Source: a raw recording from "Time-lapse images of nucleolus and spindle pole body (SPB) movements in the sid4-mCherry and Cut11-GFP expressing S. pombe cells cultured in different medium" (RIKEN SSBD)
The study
Live cells in five media (YEA with 3% glucose, taken here as the reference; YEA with 0.04% glucose; YEA with 3% glucose and NH4Cl; EMM; EMMG) were filmed to ask how nutrients affect movements in the nucleus. Each medium was imaged on a single day.

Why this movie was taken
It is one of several fields in EMM minimal medium (standard recipe: ammonium as nitrogen source), not chosen for any event. Green: Cut11-GFP, nuclear envelope. Magenta, taken about 5 s after green: a marker of uncertain identity, listed as Sid4-mCherry (spindle pole body) but in a dataset named "nucleolus"; the body is about 1 µm wide, so probably nucleolar (inference). Overlap is white; cell bodies are faint background. Single panel, spinning-disk confocal, 0.16 µm per pixel, 61 frames 30 s apart (0 to 30 min). Each frame is a maximum projection of 41 planes 0.2 µm apart, lightly smoothed, with fixed contrast, so depth is lost and envelopes can look like mottled discs. No bleaching or drift correction. Nineteen black frames are missing files, not events. No stimulus recorded; temperature and time in medium unknown.

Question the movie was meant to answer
How, if at all, do the nuclear envelope and the magenta-labelled body move or change shape over 30 min in EMM?

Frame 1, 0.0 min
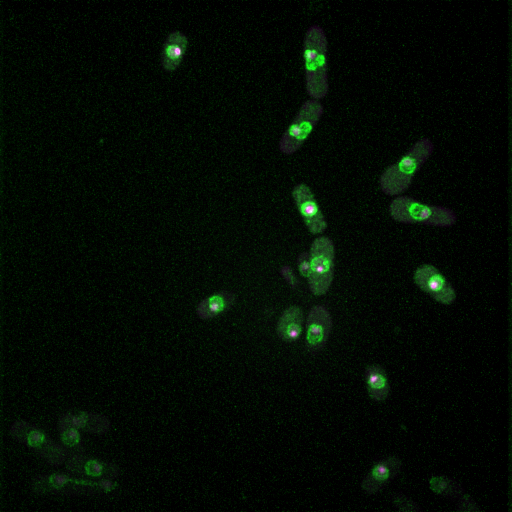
Fission yeast keep their nuclear envelope intact through mitosis, so one continuous membrane must hold its shape during growth and stretch when the chromosomes separate. Cut11-GFP, a transmembrane nucleoporin, marks that membrane through its pore complexes. The second marker is probably nucleolar: it labels a broad body at one side of most nuclei, whereas a spindle pole body should be a much smaller dot on the envelope. In other work, interphase microtubules attached near the spindle pole body push against the cell ends, rocking and centring the nucleus, while the nucleolus usually occupies the side away from that pole. The movie asks how much the envelope and this body move or deform in EMM.

Most cells hold a single rounded nucleus, often near mid-cell, consistent with interphase. One faint cell among the dim group has two envelope masses joined by a thin Cut11 strand, each with weak second-marker signal, as expected of late anaphase in a closed mitosis. A few nuclei near the top look two- or three-lobed, and another is elongated with internal folds; these may be deformed envelopes or lobes overlapping in projection. Marker intensity varies widely between cells, possibly reflecting differences in expression or physiological condition. A single frame cannot yet show movement.

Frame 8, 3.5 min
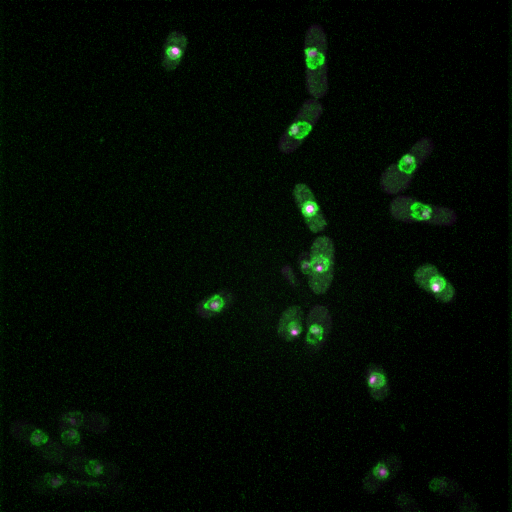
Interphase nuclei change shape within half-minute steps while staying near the same cell positions, so the envelope is flexing more than the nuclei are travelling. The nucleus of the second cell from the top is drawn out at 2 min into a blunt beak along the cell axis, reaching about 2.6 µm from its centre on the side away from the probable nucleolus. Its deep cleft smooths out meanwhile, a notch returns at 3 min, and the nucleus is a single oval now. This favours a deformable single envelope over two overlapping nuclei. The long, folded nucleus at right opens toward an oval near 2 min, then appears indented again. The isolated mid-left nucleus goes from roundish to pointed along the cell axis between about 2 and 3.5 min. Microtubule forces or changing membrane tension could do this, though rotation under projection could mimic part of it.

The probable nucleolus mostly keeps its side, but in one isolated dim-cytoplasm cell near the lower edge it swings by roughly 70° between 2 and 3.5 min while the envelope stays round, so that nucleus has probably turned.

In the anaphase cell, the Cut11 strand persists but no longer visibly reaches the daughter masses, and one has faded. Bridge disassembly is possible, but weak signal or bleaching could also explain it.

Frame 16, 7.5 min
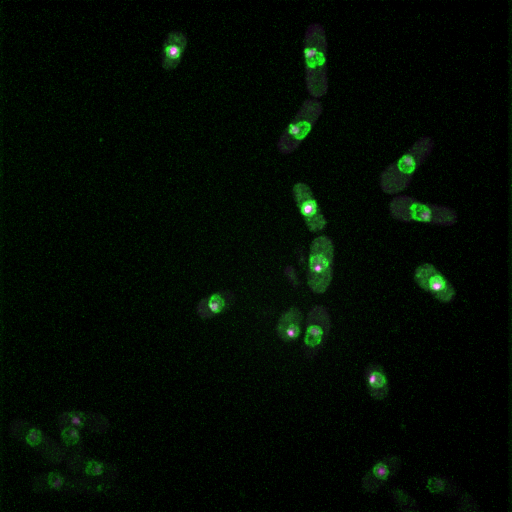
The late-anaphase cell is probably dismantling its nuclear bridge: the Cut11 strand, still long at 5 min, shortens by 5.5 min and is only a small spot, toward the far daughter's side, at 7.5 min. Its nearer daughter nucleus keeps a clear, rounder envelope, so bleaching alone is an unlikely explanation. Loss of focus is harder to exclude, since a small nucleus beside the large bright-cytoplasm cell, visible until 5.5 min, is missing at 7.5 min and has probably left the imaged depth. In other fission yeast work, pore complexes are removed locally from the bridge midzone before the membrane opens and the daughters separate.

Interphase envelopes bend reversibly. The isolated mid-left nucleus rounds up by 4.5 min, draws to a point again at 5.5 min and is oval now; the folded right-hand nucleus smooths, then becomes angular again. In the second cell from the top, the cleft reappears beside the probable nucleolus, so its earlier loss was temporary. Changing microtubule pushes on slack membrane could produce this.

Nuclei in cells with stronger diffuse cytoplasmic signal stay compact and nearly unchanged, perhaps reflecting a different physiological state.

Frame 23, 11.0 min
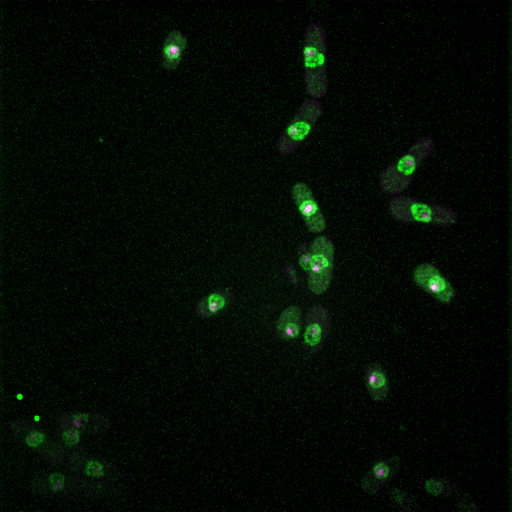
Nuclear envelopes in the dimmer-cytoplasm cells are still being pulled out and springing back, which points to short-lived local forces on a flexible membrane. The topmost cell's nucleus extends a tapered Cut11 tip along the cell axis at 8.5 min, still drawn out at 9 min and withdrawn by 10 min. The folded right-hand nucleus opens to an oval near 9 min, puts a small tip toward one cell end at 10 min, then rounds again. The first tip lies away from the probable nucleolus, the second right beside it, so the force is not confined to one pole. Microtubules pushing or pulling at the spindle pole body, or at other envelope sites where they attach in other work [PMC6829894], probably cause this, but rotation in projection could contribute. In the second cell, the cleft closes again and the nucleus is nearly oval, while the probable nucleolus keeps its side.

The small nucleus beside the large, bright-cytoplasm cell is back with both markers at 8 min. It had been visible since the start and was missing only at 7.5 min, so it probably dipped out of the imaged depth rather than losing and rebuilding an envelope.

The last bridge spot is no longer distinct, consistent with continued bridge disassembly, though weak signal limits this.

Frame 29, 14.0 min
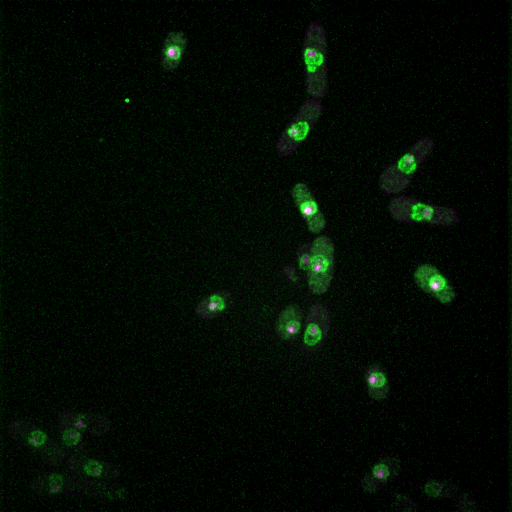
The nuclear envelope keeps deforming locally and recovering within about a minute, and in this interval the largest bulges form on the side away from the probable nucleolus. In the second cell, the nucleus is drawn to a point along the cell axis at 12.5 min, toward the end that abuts the topmost cell, rounds by 13.5 min, then regains its notch beside the nucleolar body. The topmost nucleus has no tip at 13.5 min but a small Cut11-lined bud along the cell axis at 14 min, pointing the same way as its earlier tip. The folded right-hand nucleus stays angular and indented.

Since the spindle pole body usually lies away from the nucleolus, this polarity fits microtubules displacing membrane near that pole, where envelope fluctuations are largest in other work [PMC6829894]. Neither is identified here, and the folded nucleus's tip at 10 min lay beside the nucleolus, so internal forces or slack membrane remain possible.

In the isolated mid-left cell, Cut11 now looks weaker over the nucleolar side, from rotation or from locally sparser pores, which are known over the fission yeast nucleolus [PMC8967992].

Near the lost anaphase daughter's place, faint Cut11 spots show at 13.5 to 14 min, possibly that nucleus returning to the imaged depth. Bright-cytoplasm nuclei remain compact, so the contrast between cells persists.

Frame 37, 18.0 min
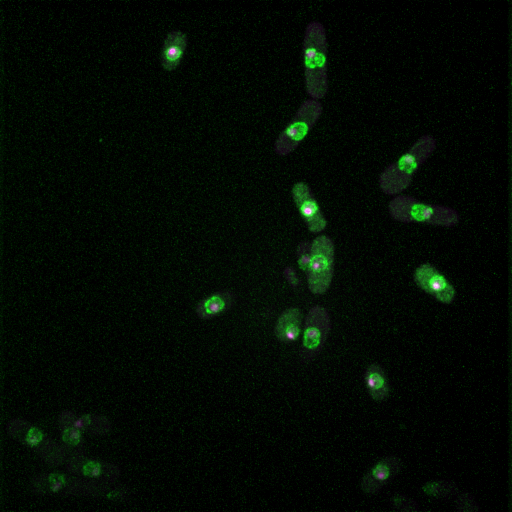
The nuclear envelopes are still flexing, and the topmost cell again shows a bulge that does not last. Its Cut11-lined bud has gone by 15 min, yet the nucleus does not become round: at 16.5 to 18 min it has the same lobed form as at the start, with the probable nucleolus in one lobe. Only the bud was transient; the lobes look persistent, as expected if brief microtubule pushes act on an envelope with spare membrane. The second cell's nucleus is a smoother oval by 18 min.

In the isolated mid-left nucleus, Cut11 now outlines the nucleolar side too, largely enclosing the body by 16.5 to 18 min. The earlier gap was thus not fixed, which favours reorientation, although pore redistribution remains possible.

In the adjacent pair below the large bright-cytoplasm cell, the dim cell's nucleus moves by roughly 0.4 µm toward its elongating end while its other end stays put, so this is nuclear travel, not whole-cell movement. In other work nuclei follow growing tips even without microtubules [PMC8015250].

The faint Cut11 near the lost anaphase daughter's place persists. Bright-cytoplasm nuclei remain compact, and no nucleus visibly begins dividing.

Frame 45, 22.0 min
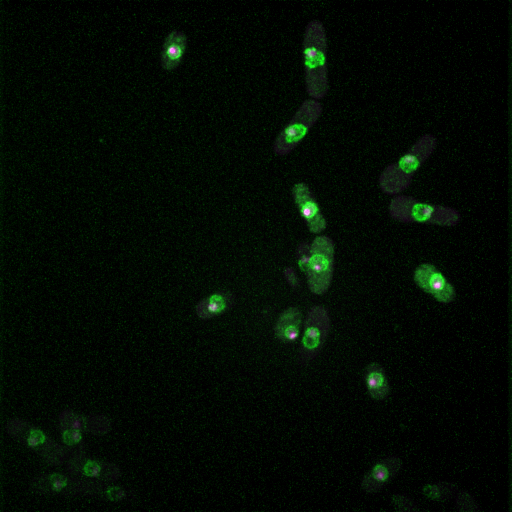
The interphase envelopes go on deforming and partly recovering, and deformation now reaches both ends of a nucleus. In the second cell, the smooth oval is drawn out at 19 to 19.5 min into a corner beside the probable nucleolus, toward the cell's elongating end, and the whole nucleus shifts about half a micrometre that way. By 20 min the corner is gone and a point projects from the opposite side instead; that retracts by 21.5 min, and the nucleolar-side corner is back at 22 min. Forces alternating between the two cell ends would explain this, as when microtubules push in turn at each end in other work [PMC6829894]; neither microtubules nor the pole body is identified here. The topmost nucleus stretches its nucleolar lobe along the cell axis at 18.5 to 19 min and draws it back by 20 min. The folded right-hand nucleus opens into a rounder outline.

In the isolated mid-left cell, the nucleolar body sits at the edge nearest one cell end by 21.5 to 22 min, and Cut11 is again weak over it. The gap seen at 14 min therefore returns. Rotation could hide and reveal a persistently pore-poor patch over the nucleolus, but shape change is also possible.

Bright-cytoplasm nuclei remain compact, although in some of them the nucleolar body is drifting around the nucleus. The faint nucleus near the lost anaphase daughter's place becomes a clear ring by 21.5 to 22 min, so that daughter had probably only left the imaged depth.

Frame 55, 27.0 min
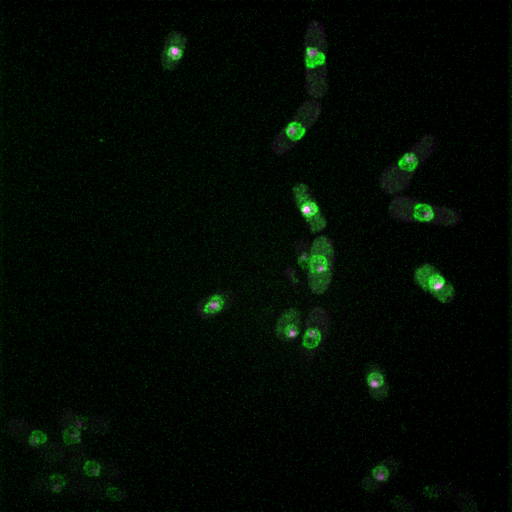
The nuclear envelopes keep yielding and recovering. In the second cell the nucleus rounds up by 23.5 min, puts out a short point at 24.5 min, and is round again by 25.5 min, still displaced toward the elongating end. The point lies on the side away from the probable nucleolus, like those at 2, 12.5 and 20 min, but is smaller and angled well off the cell axis, so the site is similar rather than identical. Microtubules are a probable cause. The topmost nucleus bulges at 25.5 min in the same direction as its tips at 8.5 and 14 min and is blunt again by 27 min, while its lobes remain, which suggests a lasting excess of envelope or an internal constraint. The folded right-hand nucleus becomes angular and indented by 23.5 min and reopens to an oval by 27 min, so its earlier rounding was temporary too.

In the isolated mid-left nucleus the nucleolar body stays at the edge until 25.5 min, but by 27 min the nucleus is stretched along the cell axis and Cut11 extends past the body on both sides. Rotation or membrane drawn out around the nucleolus could explain this.

Round, compact nuclei show the opposite behaviour: they barely deform, but some turn. In the short cell at lower right the nucleolar body moves by about 45° around the nuclear edge in these 5 min, and it also moves in a bright-cytoplasm cell.

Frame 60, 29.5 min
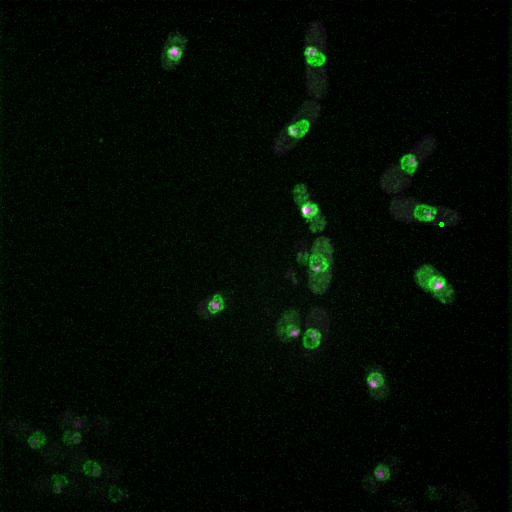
The second cell's nuclear envelope gives the clearest sign yet of a recurring, localized force. The nucleus is round at 27 min and drawn into a narrow, Cut11-lined beak by 28.5 min, its tip nearly 3 µm from the centre and directed toward the end that abuts the topmost cell. By 29.5 min the beak has withdrawn into a blunt lobe, leaving the nucleus elongated, and the nucleus has moved back by about half a micrometre or more from its place nearer the elongating end. It is the longest of several excursions away from the probable nucleolus, which stays at the opposite side. Microtubules pressing on the elongating end and driving the spindle pole body away from it are a good candidate, though neither is identified here.

The folded right-hand nucleus lengthens along its cell, turns angular and has crept toward its own elongating end; the bright dot beside that cell appears only now and is no evidence of a nuclear event. The isolated mid-left nucleus loses its axial stretch, narrowing across the cell instead, with Cut11 around the nucleolar body. The topmost nucleus shifts from three lobes to two, the nucleolus in the smaller.

Bright-cytoplasm nuclei stay compact, and none visibly divides. Nuclei in the elongating cells thus both deform reversibly and travel modestly, while several compact nuclei have turned, carrying the nucleolar body around the edge.

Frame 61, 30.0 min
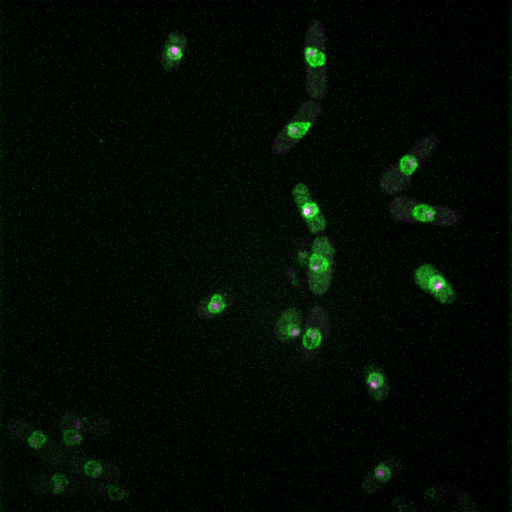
The second cell's nuclear envelope is pushed or pulled out again within a single half-minute: the blunt lobe at 29.5 min is now a sharp beak with a bright Cut11 tip, pointing nearly the same way as at 28.5 min, while the probable nucleolus stays at the other end. The quick return to nearly the same place fits a persistent attachment site under intermittent force. In other fission yeast work, microtubules anchored at the spindle pole body press on one cell end and drive that site toward the other [PMC4490570], which could draw out such a beak. The excursions seen so far are irregularly spaced, but too many time points are missing to judge any rhythm.

The folded right-hand nucleus relaxes from angular to oval, and the one above it rounds up. The isolated mid-left nucleus, with its body near the centre, shows only a slight point. The topmost nucleus stays two-lobed, and bright-cytoplasm nuclei remain compact. Whether EMM causes this flexing cannot be judged without the other media.

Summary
Fission yeast nuclei combine a flexible envelope with microtubules that, in other work, push from the spindle pole body, keep the nucleus centred and drive most envelope fluctuations [PMC4490570]. Here the Cut11-marked envelope in several dim-cytoplasm cells repeatedly stretched, folded and recovered within a minute or so. The second cell's nucleus extended away from the probable nucleolus at 2, 12.5, 20, 24.5, 28.5 and 30 min, with the bearing varying by about 50°, but also toward the opposite, elongating end beside the nucleolus at 19.5 and 22 min. Intermittent forces from both cell ends are the likely cause, probably from microtubules, which were not imaged. The topmost nucleus put out tips or bulges in one direction at 8.5, 14 and 25.5 min and stretched its nucleolar lobe at 19 min, but stayed lobed. Nuclei in bright-cytoplasm cells remained compact, though some turned.

One late-anaphase cell lost its Cut11 bridge between 0 and about 7.5 to 11 min, probably by disassembly. Faint Cut11 returns near the missing daughter's place from 13.5 min and is a clear ring with both markers from about 22 min, roughly 2 µm from where the daughter faded, so that daughter had probably only left the imaged depth.

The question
The movie answers this largely. Envelopes in many dim-cytoplasm cells deform reversibly. Nuclei also travel modestly in elongating cells: the second cell's nucleus moves about 1 µm toward the elongating end by 19.5 min and most of the way back by 29.5 min, and two others (the folded nucleus and the right cell of the adjacent pair) advance 0.6 to 0.9 µm toward their elongating ends. The second-marker body keeps its bearing within about 25° of its mean in the second and topmost nuclei, but in compact nuclei it moves around or across the nucleus: by about 100° in the short cell at lower right, about 80° in the bright-cytoplasm cell at right, and from the nuclear centre to the edge in the upper bright-cytoplasm cell, as expected of nuclear rotation or movement of the body within the nucleus. Changes in its own shape are not resolved. Projection hides rotation in depth, the marker is uncertain, and one EMM field cannot show a nutrient effect. Angular, flexing nuclei also occur in a second EMM field, while nuclei in one rich-medium field look rounder (median circularity 0.97 against 0.93 here), but cell-cycle mix and imaging day could explain that.

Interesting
1. Five cells (second, topmost, folded-nucleus, the one above it, and the right cell of the pair) elongate by 0.8 to 0.9 µm, whereas measurable bright-cytoplasm cells lengthen by less than 0.2 µm. In three of the five the nucleus moves toward the elongating end; nuclei can follow growing tips through actin cables even without microtubules [PMC8015250]. Growth is not sufficient for flexing, since two of these nuclei flex little, and perhaps not necessary, since the isolated mid-left nucleus flexes without measurable growth. I am confident of the growth difference, unsure of the cause. Test: track tip growth, nuclear position and envelope shape with a microtubule marker and a viability dye, then depolymerize microtubules or actin separately.

2. Elongated, flexing nuclei mostly keep their orientation while several round nuclei turn. Microtubule bundles attached to the envelope may hold orientation as well as deform it; this is a guess. Test: image a verified pole-body marker, tubulin and a verified nucleolar protein in 3D every few seconds in both kinds of cell.

3. Cut11 is often weak over the nucleolar body, as in the isolated mid-left nucleus (14 and 22 min). Pore density is known to be about 20% lower over the fission yeast nucleolus [PMC8967992], so the gap is probably partly real, sharpened or hidden by rotation. Confidence is moderate. Test: compare another nucleoporin and a general membrane marker in unprojected stacks.

